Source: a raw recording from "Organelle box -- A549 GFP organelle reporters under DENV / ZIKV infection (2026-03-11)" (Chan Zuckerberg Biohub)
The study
Live A549 human lung adenocarcinoma cells, each well carrying one GFP-tagged organelle marker, were imaged in 3D every 6 h on a spinning-disk confocal, in two uninfected replicate wells and in wells given Dengue or Zika virus.

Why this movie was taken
It is one of nine LAMP1 fields from the Zika well (D2), part of a systematic collection and not chosen for what it shows. Fields of one well may overlap and are not independent replicates. Left: GFP-tagged LAMP1, a marker for lysosomes, as a maximum projection that may not span the cells' whole depth, reduced in size, gamma 0.7, fixed contrast; the brightest parts can saturate. Right: one plane of label-free phase, reconstructed from brightfield. Scale 0.353 µm per pixel. There are 4 frames, at 0, 6, 12 and 18 h after the first; filming began a few hours after virus was added, and the dose is not given. No channel reports which cells are infected. Cells can move, divide or detach unseen between frames. Bleaching, drift and focus were not corrected.

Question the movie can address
Do the LAMP1 signal, its distribution, or cell shape and number change over 18 h in a Zika-exposed well, and how does this compare with the uninfected and Dengue wells?

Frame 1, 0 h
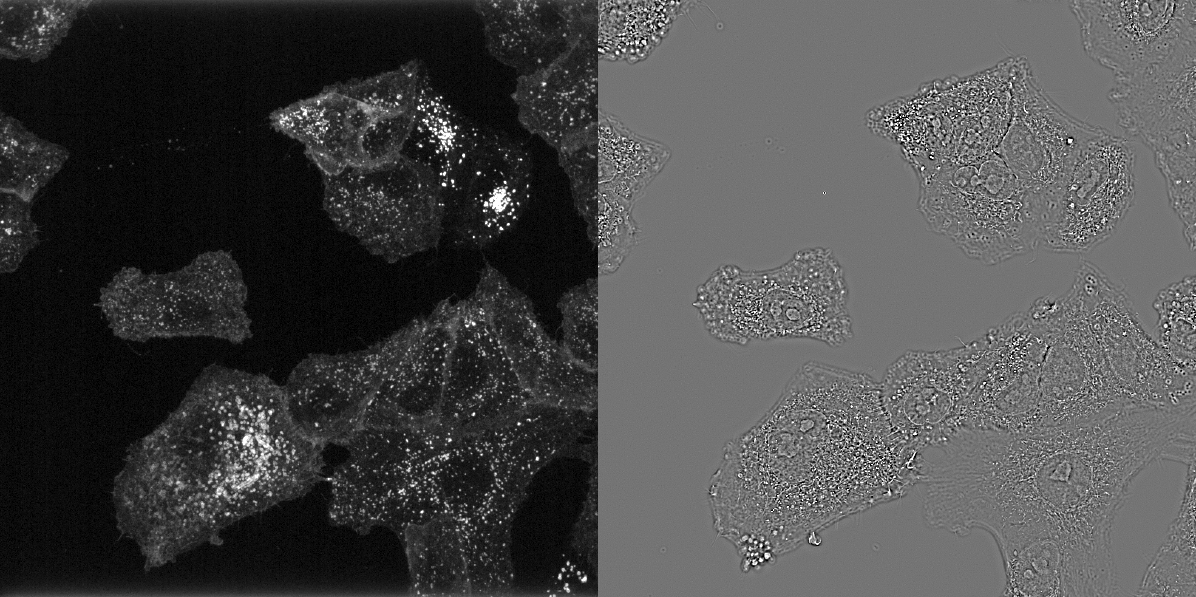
These A549 lung epithelial cells carry GFP-LAMP1, a heavily glycosylated protein of the late endosome and lysosome membrane. In other cells, LAMP1 leaves the Golgi and reaches lysosomes directly or by way of the plasma membrane. Motors then move lysosomes along microtubules, inward toward the nucleus or outward toward the edge, as the cell digests endocytic and autophagic cargo. Zika virus is known to use this pathway to enter, fusing in acidified endosomes before replicating on ER membranes, so the experiment asks whether infection later alters lysosome amount or position.

A few hours after virus addition, the cells are still spread and attached in loose islands, with nuclei and nucleoli visible in phase and no widespread rounding. Most hold separate LAMP1 puncta scattered through the cytoplasm, over a faint haze and outlined borders that probably include LAMP1 at the cell surface. The large cell beside the lower island instead packs swollen-looking, crowded lysosomes to one side of its nucleus, and two neighbours in the upper island have intense clusters but little surface signal. Uneven reporter expression, lysosomal load or early infection could each explain these differences. Nothing here marks infected cells, so this variety is the baseline, not a Zika effect.

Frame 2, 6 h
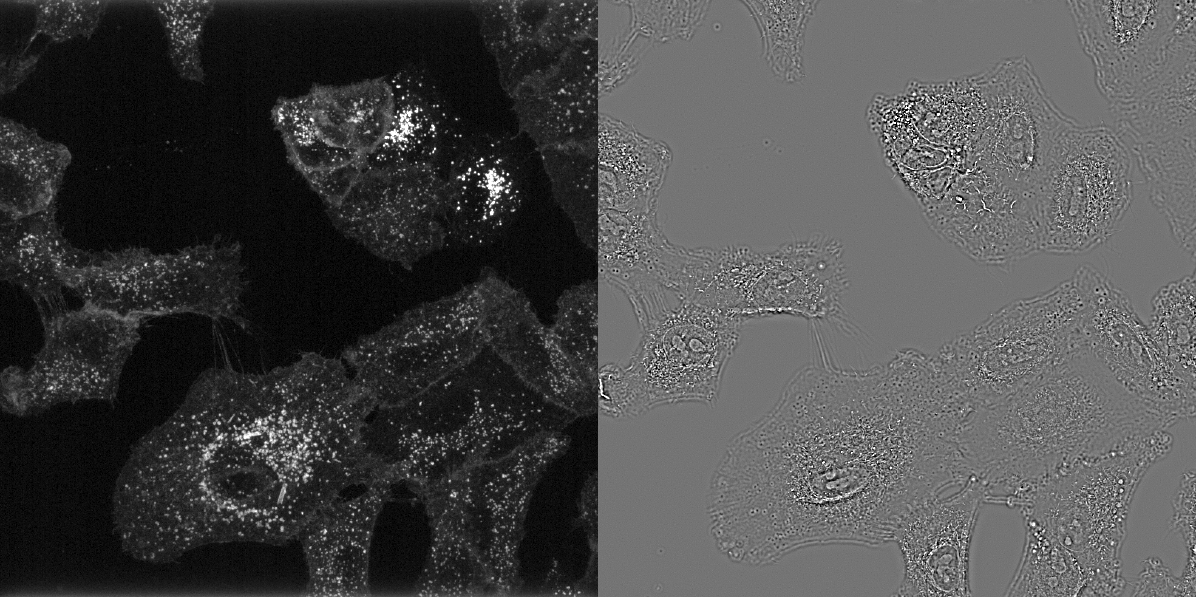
The cells spread over bare substrate and rearrange their contacts, without a lysosome response that could be assigned to Zika. They now cover about 56% of the field, up from 48%. Mean LAMP1 brightness within cells falls by about 15% while the field's total barely changes, as expected if flatter cells spread the marker thinner; bleaching may add to this.

In the large cell, probably the same one, lysosomes that had crowded to one side of the nucleus now also encircle it, with little LAMP1 over the nucleus itself. Nuclear movement, spreading and microtubule-based transport could together produce this. A few LAMP1-rich structures there are straight rods, the clearest about 7 µm long and 2 µm wide; one was perhaps already present at 0 h. That width suits lysosomes stretched around solid cargo better than thin tubular lysosomes.

The once-isolated cell, if it is the same one, now touches neighbours, and fine LAMP1-outlined fibres span the gap to the large cell. These are probably retraction fibres or filopodia, and they support a surface pool of LAMP1. The two intense clusters in the upper island persist, so that difference between cells lasts for hours. Nuclei remain visible, with no widespread rounding or loss.

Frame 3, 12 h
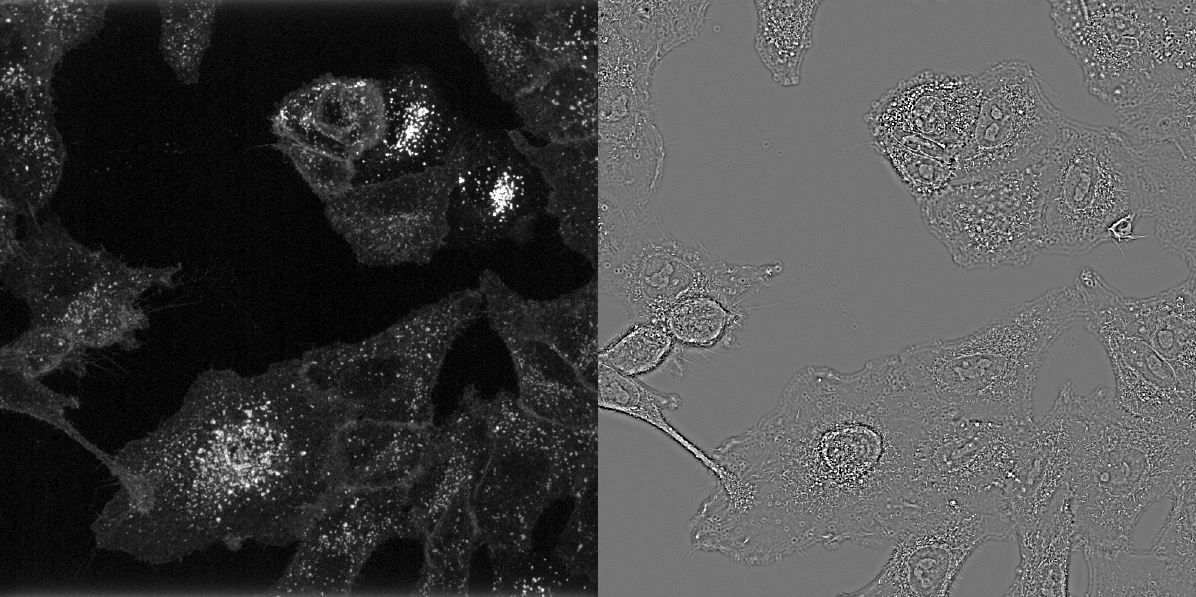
The large cell has drawn its lysosomes closer around the nucleus: the LAMP1 ring with a dark nuclear centre is now a crowded disc that overlies it in projection. Phase shows a rounder, sharply rimmed nuclear region while the cell edge stays spread. Net dynein-driven inward transport or a thickened cell centre could each explain this. Rods are still present there. If they are the same ones, solid cargo becomes more likely, since lysosomal tubules usually remodel within minutes.

The neighbouring group has pulled back, losing its fine bridges and trailing new retraction fibres, while one cell reaches the large cell through a long, LAMP1-lined process. Two compact, rounded cells now sit side by side. They may be daughters of an unseen division, though stress-induced rounding is possible. The upper island keeps its two intense clusters. Most cells remain spread, so these changes are local and cannot be assigned to Zika.

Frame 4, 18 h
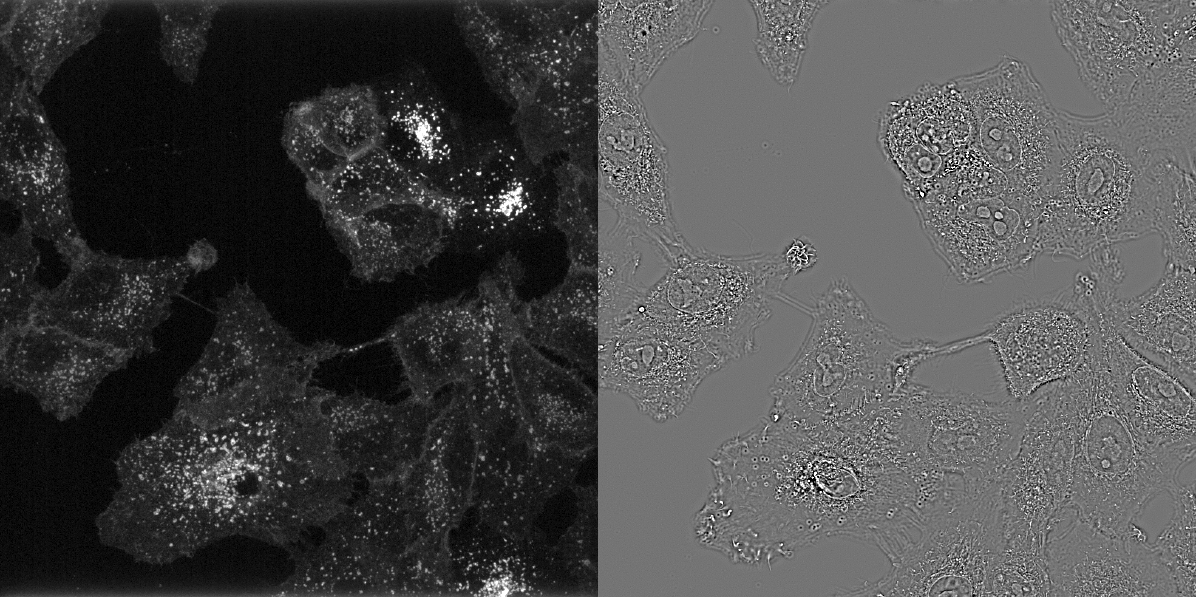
The cells keep migrating and re-spreading rather than converging on one lysosome pattern. In the large cell, lysosomes have shifted off part of the nuclear region, leaving a dark patch there, but most of the crowd stays beside and over the rest. About half the LAMP1 puncta signal still lies within 15 µm of the nuclear centre, against about 60% at 12 h, so the inward packing has eased only slightly. The sharply rimmed nuclear region also looks smaller, roughly 16–18 µm across instead of 23 µm, so a changing cell centre or nuclear movement could explain the new pattern as well as outward transport.

The rounded pair is gone, and spread cells with clear nuclei occupy that area. If these are the same cells, a completed division or a passing contraction fits better than death. A small, granular, rounded body at the tip of one could be a retracting cell end, a fragment or a small dying cell.

A spread cell now occupies the gap above the large cell, still joined by a fine fibre to the group opposite. Where the lower sheet has opened, a tether carrying LAMP1 puncta runs to a compact, granular cell, probably one that contracted as it pulled away. The upper island's two intense clusters persist, and a third such cluster now lies at the field's lower edge, probably in a cell moving in. Cells cover slightly more ground, about 63% of the field, with no widespread rounding or loss. Without an infection marker, none of this can be attributed to Zika.

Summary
In these A549 cells, GFP-LAMP1 marks lysosomes and late endosomes, and a weaker surface signal outlines cell borders. Lysosome position reflects a balance of inward and outward transport, reset as cells spread, contract and move.

At 0 h most cells held scattered puncta. In the large lower cell, lysosomes were crowded to one side of the nucleus; they encircled it at 6 h and packed over it at 12 h. By 18 h they had shifted off part of the nuclear region, leaving a dark patch, but most of the perinuclear crowding remained. Two upper-island cells kept intense clusters in every frame, and a similar cluster appeared at the lower field edge by 18 h.

Meanwhile cells spread or moved in, from about 48 to 63% of the field. Neighbours gained and lost contacts, leaving fine fibres at 6, 12 and 18 h and a LAMP1-bearing tether to a compact cell at 18 h. A rounded pair at 12 h gave way to spread cells, probably through an unseen division or temporary contraction. A small granular body at 18 h may be a retracting cell end, a fragment or a dying cell. Most cells stayed attached and spread.

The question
Partly. LAMP1 distribution and cell shape change in individual cells, most clearly in the large cell, but not in a common direction. Across the field, mean LAMP1 brightness within cells falls by about 22% over 18 h while the total stays within about 10%, so the marker is spread over more cell area; bleaching and saturation affect both values.

This dimming is not specific to Zika. The same measurement falls by 17% in a second Zika field, 25 and 28% in two uninfected fields and 15 and 23% in two Dengue fields, and puncta per cell area fall in all six. Isolated cells with intense clusters, retraction fibres and occasional rounding also occur in uninfected wells. The two Zika fields gain less covered area (about 9–15 percentage points) than the uninfected (22–27) or Dengue fields (17–30). Starting density and local migration differ, and the two Zika fields come from one well, so this is a lead and not a virus effect. Cells cross the field edges, so their number cannot be followed reliably. With no infection marker, neither the changes nor their absence can be assigned to Zika.

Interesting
1. Two upper-island cells hold intense lysosome clusters with little surface LAMP1 throughout. They may send more LAMP1 directly to lysosomes, retrieve it faster from the surface, or have a heavy lysosomal load. The persistence is clear, the cause unknown; a similar cell in an uninfected well shows that virus is not required. Surface LAMP1 labelling without permeabilization, plus a degradation probe and viral antigen stain, would help separate these.

2. LAMP1-lined contours in the upper island look nested, most clearly at 6–18 h and perhaps already at 0 h, as if one cell wraps another. Overlap or tight packing is most likely; cell-in-cell invasion, known in other epithelial cells [PMC5505699], is possible. My confidence is low. Full z-stacks with membrane and junction labels would decide.

3. The large cell contains LAMP1-rich rods at 6 and 12 h, the clearest about 7 µm long and 2 µm wide, and phase suggests round vacuole-like bodies near its nucleus at 18 h. Solid cargo or altered endolysosomes could explain these, and Zika can induce ER-derived vacuoles in other cells [PMC6971992]. I am fairly sure of the rods, less so of the vacuoles, and cannot link them. Faster imaging, electron microscopy, and ER and viral envelope staining would test this.

